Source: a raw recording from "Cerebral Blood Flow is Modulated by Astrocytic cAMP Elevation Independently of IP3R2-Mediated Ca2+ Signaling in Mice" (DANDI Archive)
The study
The authors ask whether raising cAMP in astrocytes changes the diameter of brain blood vessels, and whether this needs calcium release through IP3 receptor type 2 (IP3R2). bPAC, a bacterial enzyme that makes cAMP under blue light, was expressed in mouse cortical astrocytes by AAV.

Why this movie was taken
It is one of many recordings comparing IP3R2 knockout and wild-type mice; it was not chosen for what it shows. Awake female IP3R2 knockout, 16 weeks, somatosensory cortex from above, one-photon macroscope. Albumin-mScarlet labels plasma, so surface vessels are bright; astrocytes, cAMP and calcium are not shown. Left: fluorescence. Right: smoothed change from the first 14 s, -5% (black) to +5% (white), mid-grey none. Bright lines along both walls mean widening, dark lines narrowing, one of each movement. Blue light 14.2 to 15.2 s; its leak can dim all vessels during the pulse. The clip is an excerpt, 0 to 89.4 s, 150 frames 0.6 s apart, each averaging 3 raw frames. Small sideways shifts were corrected and broad brightness changes divided out, but slow, even brightening may still come from background bleaching. Scale not recorded; view may be rotated or mirrored.

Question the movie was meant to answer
Does the diameter of surface vessels change after the light pulse in a mouse lacking IP3R2, and if so which vessels, in what direction and when?

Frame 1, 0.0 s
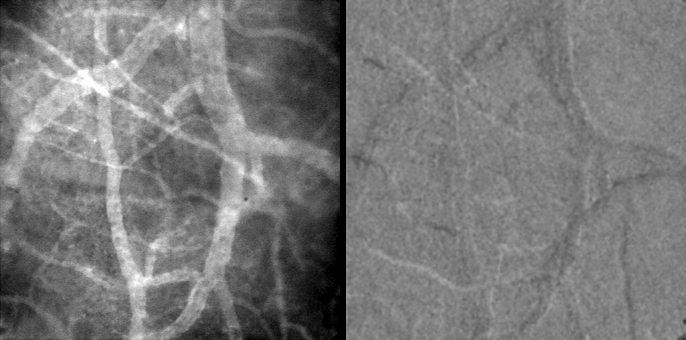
The surface vessels of somatosensory cortex are at rest here, about 14 s before the blue pulse, and albumin-mScarlet fills their plasma so that each lumen outlines itself. The broad trunk and its wide branches are probably pial veins. The long vessel of even calibre that crosses the wide venous branch and gives off thin side branches is probably a pial artery, judged by calibre and course. A narrower vessel also crosses obliquely, formed near the wide branch with two legs; its class is less clear. Arteries carry a continuous coat of contractile smooth muscle that sets their diameter, while veins have little and mostly follow pressure and volume passively.

Astrocytes, unseen here, wrap vessels in the tissue with endfeet and can release vasoactive signals. Light will drive bPAC to make cAMP inside them. Without IP3R2, their main route for releasing stored calcium is missing, so any diameter change that follows would argue that cAMP can act without it.

The resting bed is not perfectly still. The large trunk is lighter along one wall and darker along the other, which indicates slight displacement rather than dilation. A venule lower in the field and the oblique vessel are faintly brighter than their baseline average while a streak in the lower trunk is darker, perhaps from uneven plasma and cells in the flow. These fluctuations set the level any light response must exceed.

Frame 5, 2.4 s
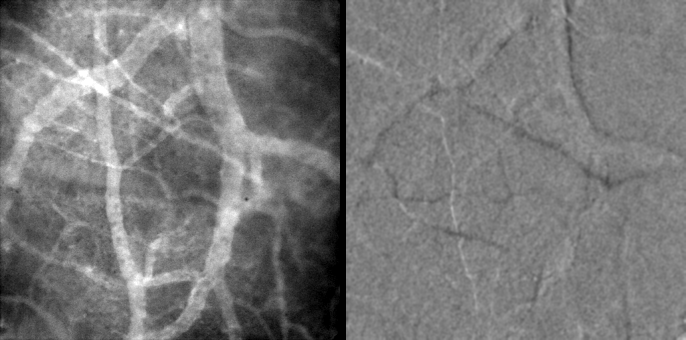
The long, probable artery is just beginning to change by 2.4 s, well before any light, while the cortex shifts slightly in the awake mouse. Its brightening is clear along one wall only, and its width is about 4% above the pre-pulse mean, so displacement and a first slight widening are both possible. The wall of the great trunk that was lighter at the start is now dark and the trunk's two walls disagree, which fits movement better than dilation or constriction.

The oblique vessel goes from faintly brighter to darker along much of its course within one frame. So sudden a switch, coinciding with the wall shifts, could come from movement, focus or a change in the blood filling it.

A winding fine vessel carries a plasma-poor stretch, probably richer in red cells, which exclude the label: it fills the stem, then passes the vessel's fork and runs on along both limbs by 1.8 to 2.4 s. A response to astrocytic cAMP will need to persist, involve both walls, and stand out from such fluctuations.

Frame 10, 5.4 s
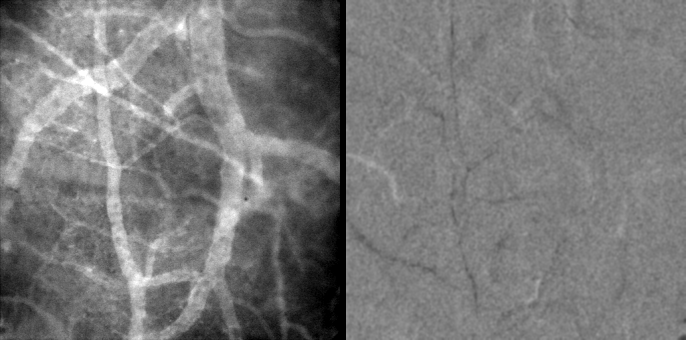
The long, probable artery dilates briefly without any light, then relaxes. Both walls move outward and its width rises about 9% above the pre-pulse mean at 3.0 and 3.6 s, is down to 3% by 4.2 s and falls slightly below the mean by 5.4 s. A thin side branch brightens with it, while the great trunk beside it hardly changes width, so a uniform loss of focus is an unlikely sole cause.

The great trunk does shift sideways at the same time, so a body movement probably accompanied the event. In other awake mice, pial arteries start to dilate within about 0.6 s of locomotion onset (PMC7556878), so a rise this fast is plausible for smooth muscle; pressure or tissue movement could add to it.

The oblique vessel darkens along its whole length at 3.0 s, then clears from the great trunk onward. Starting everywhere at once does not look like a carried stretch of blood, whereas the clearing does; slight narrowing, displacement or a change in its filling could explain the start. At 4.2 s the large veins lighten across their lumens rather than at their walls. Spontaneous two-walled arterial changes of a second or two therefore occur without the pulse.

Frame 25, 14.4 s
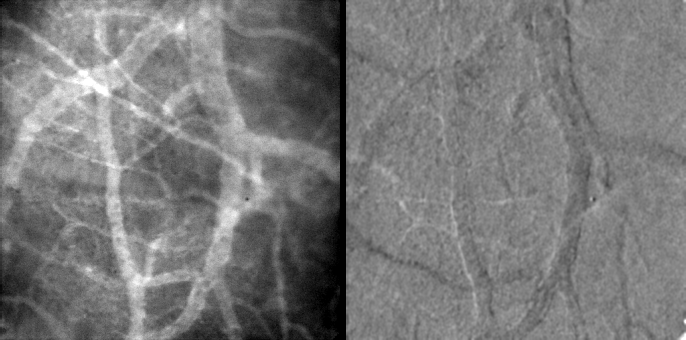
The blue pulse has just begun, and no vessel shows a clear diameter response. bPAC has had only about 0.2 s to make cAMP, and smooth muscle usually takes longer to change tone. The long, probable artery stayed within about 3% of its pre-pulse mean from 5.4 s until light onset. The large veins now darken across their lumens, as expected from light leak, and the great trunk's walls shift the same way, so the cortex is moving at light onset.

Before the pulse, blood of uneven composition moved through the small vessels. In the winding vessel, plasma-rich blood enters the stem at 11.4 s, reaches the fork at 12.0 s and fills both limbs at 12.6 s. In the oblique vessel a plasma-rich stretch lies near the great trunk at 10.8 s, further along at 12.0 s, and at the wide branch and beyond by 13.2 s. At 10.2 s both of its legs beyond the wide branch carry dark blood up to the point where they meet. Movement along the vessel fits flow rather than calibre change, and makes a venule more likely than an artery. Plasma-poor and then plasma-rich blood also passes through the lower venule and connecting branch into the lower trunk.

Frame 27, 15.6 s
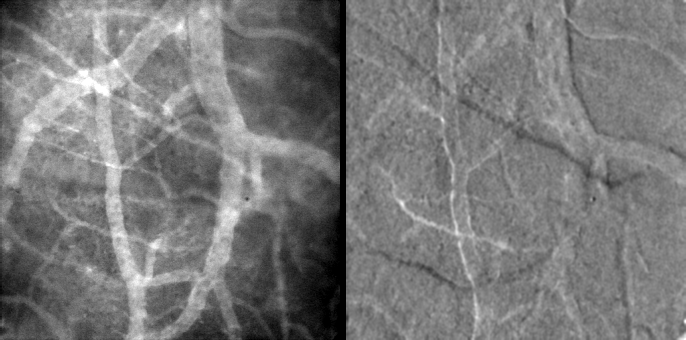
The long, probable artery widens as the pulse ends: its width is about 7% above the pre-pulse mean at 15.0 s and 11% at 15.6 s, with both walls moving outward. A thin side branch widens with it, while the great trunk, its lower continuation and the wide venous branch do not. That makes arterial relaxation the leading reading. The onset, within about 1 s of light, is fast for a signal that must pass from astrocytic cAMP to muscle but not impossible. A startle or movement at the flash is an alternative, because the great trunk is still displaced, and blue light alone can relax arteriolar muscle in mice without any opsin (PMC5290324). A similar widening near 3 s had no light, so timing alone does not identify the cause.

The oblique vessel darkens along its whole length at 15.0 s and deepens by 15.6 s, as it did near 3 s. A change along the entire vessel at once is not a travelling stretch of blood; slight narrowing, displacement or altered filling could cause it. In the winding vessel, plasma-rich blood occupies the curved limb and passes the artery.

The great trunk's lumen recovers as the pulse ends, as light leak predicts.

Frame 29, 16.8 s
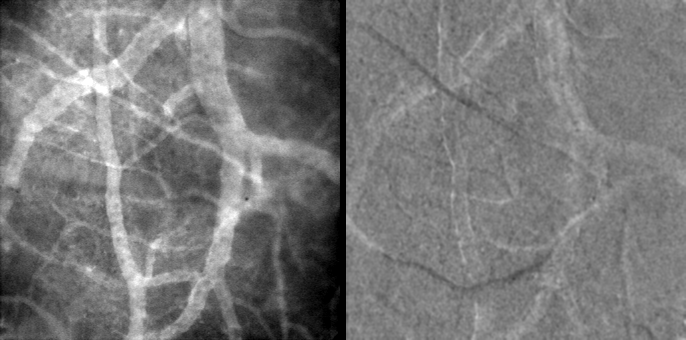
The long, probable artery reaches its peak and starts to relax: it is about 12% wider than the pre-pulse mean at 16.2 s, with both walls moved outward almost equally, and about 6% wider at 16.8 s. A rise and fall within two to three seconds looks like a short pulse of dilation, not a sustained light response. The great trunk's displacement also eases by 16.8 s, so movement and dilation travel together here as they did near 3 s.

The oblique vessel is darkest at 16.2 s, then clears first at the end near the great trunk while the far stretch stays dark. That is the direction its blood moved before the pulse, so fresh plasma is probably washing through. As a guess, if it is a dural vessel it may have narrowed with movement: in awake mice most dural vessels constrict during locomotion while pial arteries dilate quickly (PMC4181491).

Plasma-rich blood in the winding vessel's curved limb moves on toward the lower trunk. The lower venule stays plasma-poor through the connecting branch, but plasma-rich blood is entering its upstream end by 16.8 s. The partial recovery weakens a lasting cAMP effect, though later responses remain possible.

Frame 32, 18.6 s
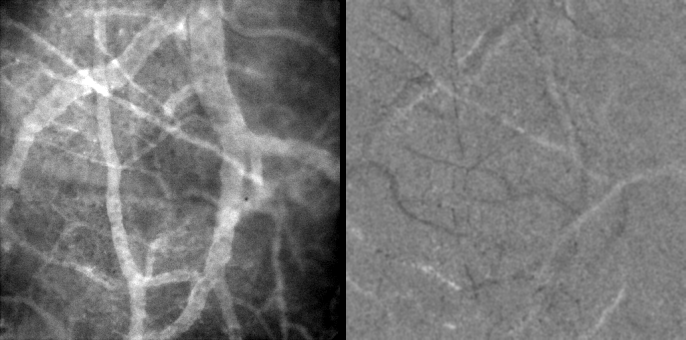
The long, probable artery has returned to rest, ending the dilation that followed the pulse. Its width is about 2% above the pre-pulse mean at 17.4 s, 1% at 18.0 s and 3% below at 18.6 s, when parts of both walls are faintly dark. The undershoot is within the scatter of the resting trace, so slight narrowing is possible but not secure. The whole event lasted under 3 s.

The oblique vessel swings from dark to slightly bright: its middle turns bright by 17.4 s and the brightest stretch lies toward the great trunk at 18.6 s. Similar brightening came before the pulse with plasma-rich blood moving along the vessel, so it is not evidence of dilation.

In the lower venule, plasma-rich blood advances from frame to frame behind the plasma-poor stretch, which clears through the connecting branch. Several fine vessels, including the winding one, darken together at 18.6 s. The wide venous branch shows unequal walls; displacement is the simplest reading, and any widening is no more than about 1 to 2%.

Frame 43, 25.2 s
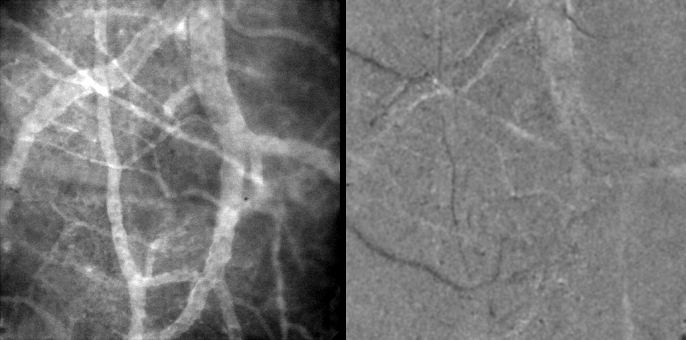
About 10 s after the pulse ended, the long, probable artery remains at rest, its width within about 4% of the pre-pulse mean, and the clearest activity is uneven blood moving through fine vessels. In the winding vessel's curved limb, a plasma-poor stretch lengthens toward the lower trunk by 19.8 s and reaches it by 21.0 s, when a dark patch also lies at the junction; its rear then follows, and a new dark stretch appears further back by 24.0 s. This limb probably drains slow, alternating cell-rich and plasma-rich blood into the vein.

The oblique vessel's brightening fades by 21.0 s, then returns as a short stretch by 24.0 s, as carried plasma would. The great trunk lightens across its upper lumen at 24.0 and 25.2 s, suggesting plasma content or focus more than widening.

The wide venous branch changes slowly and differently. Its lumen is unevenly bright, which makes its walls look opposite in sign, but its outer edges have both crept outward, and by 25.2 s it is about 3% wider than before the pulse. Slow passive filling is possible; displacement adds to it, and a link to light is unproven. The artery darkens mainly along one wall at 25.2 s, which fits movement.

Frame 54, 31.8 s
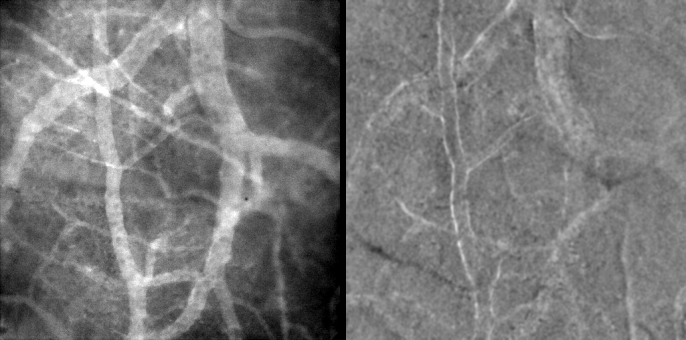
The long, probable artery suddenly dilates again, about 17 s after the light pulse. Its width was near the pre-pulse mean at 30.6 s, about 6% above it at 31.2 s and 12% at 31.8 s, with both walls bright along most of its course; the thin branch joining it widens too. The great trunk keeps its width, so uniform defocus is an unlikely sole cause, but its walls shift sideways, so the animal probably moved. The event resembles those near 3 s and after the pulse in size and speed; one of these had no light, which favours a recurring arousal- or movement-linked dilation over delayed astrocytic cAMP.

Beforehand, plasma-rich blood passed repeatedly through the oblique vessel from 25.2 to 29.4 s, most continuously at 27.6 s, and cleared by 30.6 s. The winding vessel carried a plasma-rich stretch through its stem and straighter limb, across the artery, between 27.0 and 29.4 s. At 26.4 to 27.6 s the two legs of the oblique vessel were dark up to their junction while the vessel itself was bright.

The wide venous branch holds a slight widening, about 3 to 4% over the period.

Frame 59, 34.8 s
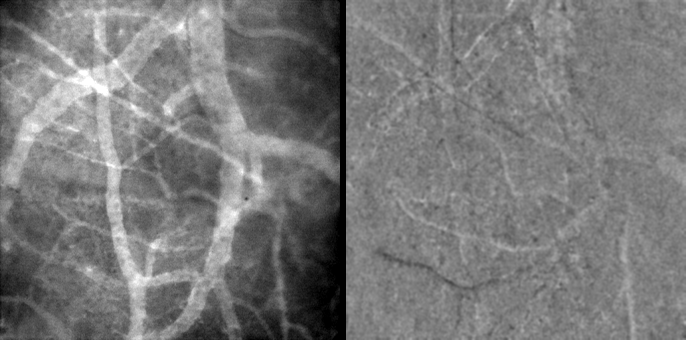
The long, probable artery's dilation lasts only about three seconds, so it is another transient, not a sustained response to the pulse. It is about 13% wider than the pre-pulse mean at 32.4 and 33.0 s, both walls still bright; about 7% at 33.6 s as one wall fades; 4% at 34.2 s and at baseline by 34.8 s. This is the third such dilation and the largest, and the first preceded the light. In other awake mice pial arteries dilate fast and veins more slowly and less during locomotion (PMC4181491), so movement or arousal is a likely trigger; behaviour is not recorded here. The great trunk's unequal walls show that the cortex moved.

The oblique vessel darkens along much of its course at 32.4 s, just after the artery begins to widen, then mostly recovers. This pairing has now occurred three times.

Blood also moves unevenly. In the lower venule, a plasma-poor stretch reaches the artery by 32.4 s and continues past it into the connecting branch by 33.0 s, with no change in the artery's own contents. Plasma-rich blood fills the winding vessel's curved limb and at 34.2 s nearly joins a streak in the lower trunk that extends into the wide side branch, so venous streams are probably flowing side by side with little mixing.

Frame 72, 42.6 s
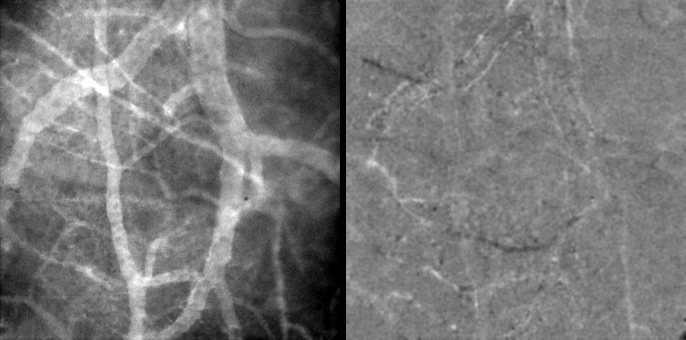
Fine vessels on the cortical surface keep carrying alternating plasma-rich and plasma-poor blood, about 20 to 28 s after the pulse, while the long, probable artery stays at its resting width. A plasma-poor stretch in the lower venule crosses the artery at 36.0 s. By 37.2 s its rear has moved on and the streak in the lower trunk has switched from bright to dark, which strengthens the reading of a venule feeding a poorly mixed venous stream. In the winding vessel, plasma-rich blood reaches the fork at 36.0 s and fills both limbs by 37.2 s, then a darker stretch follows.

The oblique vessel brightens in shifting stretches from 36.0 to 41.4 s, several of them moving from the great trunk toward the wide branch. At 42.6 s one of its two legs beyond that branch is dark. These are changes in the blood it carries, not in calibre.

The wide venous branch is now about 4% wider than before the pulse, both edges having moved outward, and the wide side branch of the lower trunk has widened by a similar amount. Unequal edges mean displacement contributes, but slow filling of connected veins is the likelier explanation.

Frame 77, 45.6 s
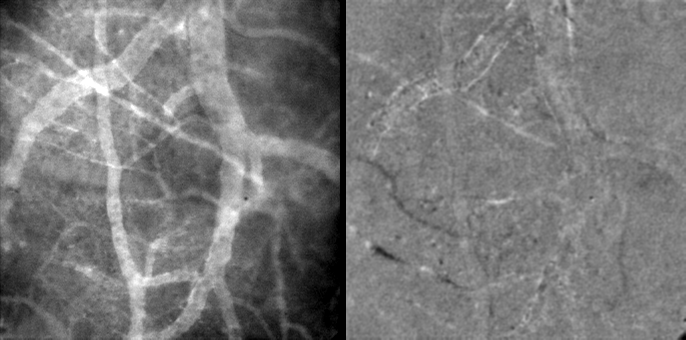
About 30 s after the pulse, the fork in the winding vessel is dividing its blood unevenly. From 42.6 to 43.8 s plasma-rich blood fills the stem and runs mostly into the straighter limb, reaching past the long, probable artery, while the curved limb receives little of it. Its rear then follows, leaving only the far part of that limb bright at 45.6 s. The next plasma-poor, probably cell-rich, stretch is already well along the curved limb at 45.6 s, when it has barely entered the straighter one. This resembles plasma skimming, known in other microvessels, where a branch draws plasma from the edge of a cell-cored stream; streams left unmixed upstream would do the same. Dividing flow is more usual in arterioles, so calling these venules is not secure, although both limbs run toward the lower trunk.

The lower venule sends alternating stretches across the artery; a dark one crosses it by 44.4 s as the connecting branch darkens.

The wide venous branch keeps both walls bright and is about 4% wider than before the pulse, so slight widening is more likely than displacement alone. The oblique vessel brightens along its middle, and the artery stays at baseline.

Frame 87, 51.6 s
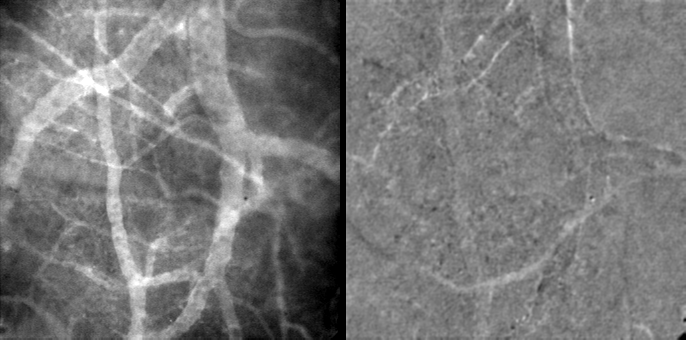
The surface veins are collecting blood from venules without mixing it fully, about 32 to 36 s after the pulse. In the lower venule, a plasma-poor stretch reaches the artery's crossing by 46.8 s and passes through the connecting branch by 47.4 s. Plasma-rich blood follows, and by 51.6 s it forms one continuous ribbon through that branch, along the lower trunk and into the wide side branch. This supports side-by-side laminar streams and suggests the wide side branch drains this territory.

At the winding vessel's fork, the plasma-poor stretch that first filled the curved limb appears in the straighter limb too by 46.8 s. A second stretch enters both limbs at 48.0 to 48.6 s and persists longer in the straighter one. The two limbs therefore share a source but receive its stretches at different times and in different amounts, through different speeds, unmixed streams or plasma skimming.

The wide venous branch remains about 5% wider than before the pulse, the wide side branch about 5% and the great trunk 3 to 4%, all by small outward shifts of both edges. Slow venous filling fits this better than sideways movement alone. The long, probable artery stays at baseline apart from changes of about 3%, and the oblique vessel's brightening fades after 47.4 s.

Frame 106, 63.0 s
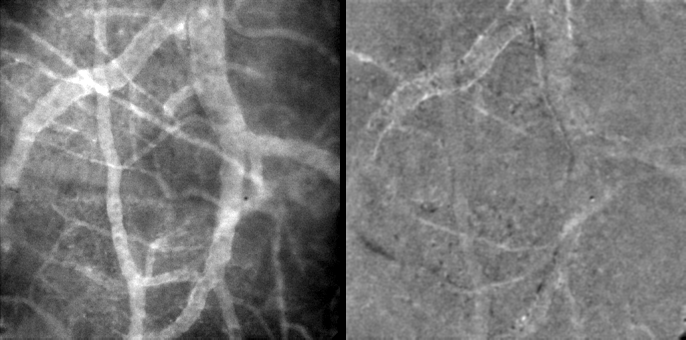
About 36 to 48 s after the pulse ended, the larger veins hold a slight widening. The wide venous branch stays 4 to 5% wider than before the pulse, the wide side branch about 5 to 6% and the great trunk 3 to 4%, far outlasting the brief arterial dilations. Veins have little muscle, so slow passive filling is probable. A delayed effect of astrocytic cAMP cannot be excluded, and sideways movement still makes the trunk's walls unequal.

The long, probable artery is at rest except near 60.0 s, when it widens by about 5% for one to two seconds, much less than the earlier events.

The lower venule keeps delivering alternating blood. Its plasma-rich ribbon is gone by 53.4 s, and plasma-poor blood fills the venule and connecting branch by 55.2 s, passing into the lower trunk by 55.8 s. At 63.0 s plasma-rich blood again occupies that branch and the lower trunk's streak, while a plasma-poor stretch waits upstream. The winding vessel also alternates, with plasma-rich blood in its curved limb around 58 to 60 s and again at 62 to 63 s. The oblique vessel brightens only in changing stretches, as carried plasma would.

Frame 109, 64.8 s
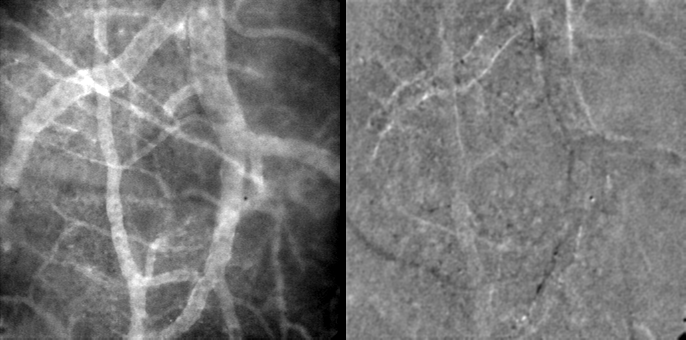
Plasma-poor blood replaces plasma-rich blood in the lower venule within about a second, showing how quickly its supply to the veins alternates. The stretch that lay upstream at 63.0 s reaches the connecting branch by 63.6 s, as the bright streak in the lower trunk fades. That venule is near baseline at 64.2 s, and another dark stretch occupies its upstream part by 64.8 s. The winding vessel also loses much of its plasma-rich signal.

A small common movement of the cortex is superimposed: the great trunk, its lower continuation and the long, probable artery all brighten along the same-facing wall by 64.8 s. The artery is at most about 3% wider then, which is within its resting scatter. The wide venous branch, at 5 to 6% above its width before the pulse, and the great trunk, at 3 to 4%, keep the slight widening they already had, so it stands apart from this movement.

The oblique vessel's bright stretches at 63.0 s mostly fade by 64.2 s, consistent with plasma passing through.

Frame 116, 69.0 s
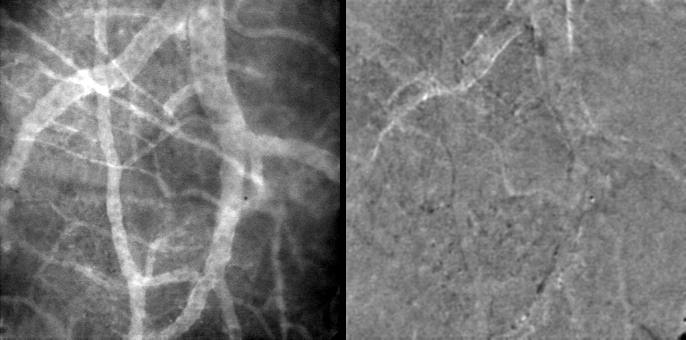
Blood of uneven composition passes through the fine vessels in turn, 50 to 54 s after the pulse, while the long, probable artery shows no new dilation. In the lower venule, a plasma-poor stretch reaches the artery's crossing by 65.4 s while the connecting branch is still bright; that branch is dark by 67.8 s. The rear then clears upstream and everything nears baseline by 69.0 s. Plasma-rich blood is strongest in the winding vessel's curved limb at 66.6 to 67.2 s, and at 69.0 s fills another fine vessel leading to the lower trunk.

The oblique vessel carries one plasma-rich stretch along its length: it lies near the great trunk at 67.2 s, along the middle at 67.8 s, and at the wide branch and on into the upper leg by 68.4 s, then fades. Blood running from the trunk side toward that leg, which also receives the other leg, is collecting rather than dividing, so this vessel is probably a venule.

The artery's wall flips from bright to dark and back, indicating displacement. The wide branch remains about 5% wider than before the pulse, slightly less along its far stretch.

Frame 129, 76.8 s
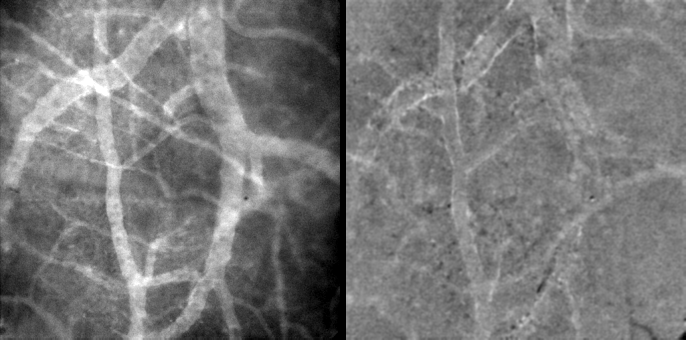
About a minute after the pulse, the long, probable artery widens slightly again. It is about 5% wider than the pre-pulse mean at 74.4 s, mainly along one wall, back at baseline by 75.6 s, then about 7% wider at 76.8 s with both walls and its lumen brighter; the thin branch joining it brightens too. These changes are about half the size of the earlier dilations. Spontaneous arterial relaxation or a shared pressure rise could cause them, and their lateness leaves any cAMP link unproven.

The diffuse band across the lower trunk at 76.8 s is blood, not a second dilating vessel. Plasma-rich blood fills the lower venule and connecting branch at 76.2 s, and by 76.8 s it forms a ribbon through the lower trunk into the wide side branch.

In the oblique vessel, a plasma-rich stretch lies near the trunk and middle at 70.2 s, around the wide branch by 71.4 s, and in the upper leg by 73.2 s, repeating the earlier direction. Such carried blood suits a venule.

The wide venous branch stays about 6% wider than before the pulse and the great trunk about 2 to 4%.

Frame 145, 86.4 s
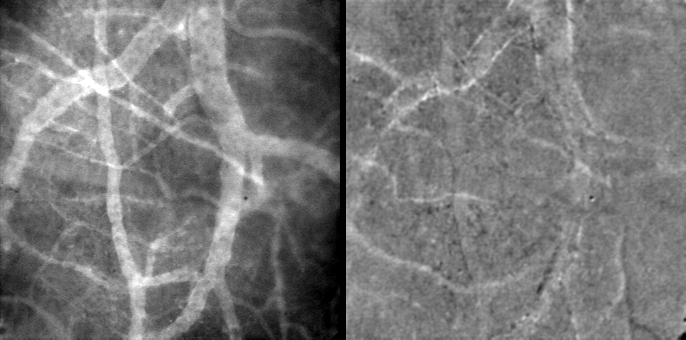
The long, probable artery relaxes, then briefly widens again, so it is fluctuating rather than settling into a light response. Its width is about 4% above the pre-pulse mean at 77.4 s, slightly below it at 79.8 s, about 4% above at 83.4 s with its lumen and fine branch brighter, and back by 84.6 s, when one wall is dark. Spontaneous vasomotion could do this; the changes are small and the walls unequal, so movement contributes.

The lower venule swaps plasma-poor for plasma-rich blood: a dark stretch spans it and the connecting branch at 83.4 s, then plasma-rich blood replaces it by 84.6 s and strengthens by 86.4 s. This blood passes the artery without visibly changing its contents, so the venule crosses the artery rather than joining it. In the winding vessel, plasma-poor blood moves along the curved limb at 84.6 to 85.2 s, and the straighter limb fills with plasma-rich blood past the artery by 86.4 s.

About 71 s after the pulse the wide venous branch is still about 5% wider than before it, though unequally between walls, and the great trunk about 3%.

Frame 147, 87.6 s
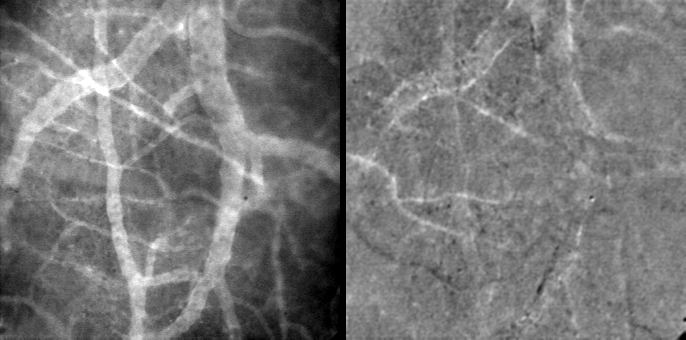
The small vessels keep passing plasma-rich and plasma-poor blood along, about 72 s after the pulse. At the winding vessel's fork, plasma-rich blood already fills the stem and the straighter limb, which crosses the artery; it moves further along that limb by 87.0 s and fills the curved limb only by 87.6 s. Around 45 s the curved limb was instead the first to take the next, plasma-poor stretch. An order that changes from one stretch to the next argues against one limb simply being slower; unmixed streams in the stem, shared out differently at the fork, or plasma skimming fit better. Dividing flow suggests an arteriole, but both limbs run toward the lower trunk, so connected venules remain possible.

In the lower venule, plasma-rich blood clears upstream by 87.0 s while the connecting branch is still faintly bright, and plasma-poor blood follows by 87.6 s.

The oblique vessel's bright stretch again moves from beside the great trunk toward the wide branch, so carried plasma fits better than a change in muscle tone.

The long, probable artery shows only a faint, uneven wall line, about 3% at most, so no renewed dilation. The wide venous branch keeps its slight widening, and the great trunk its smaller one.

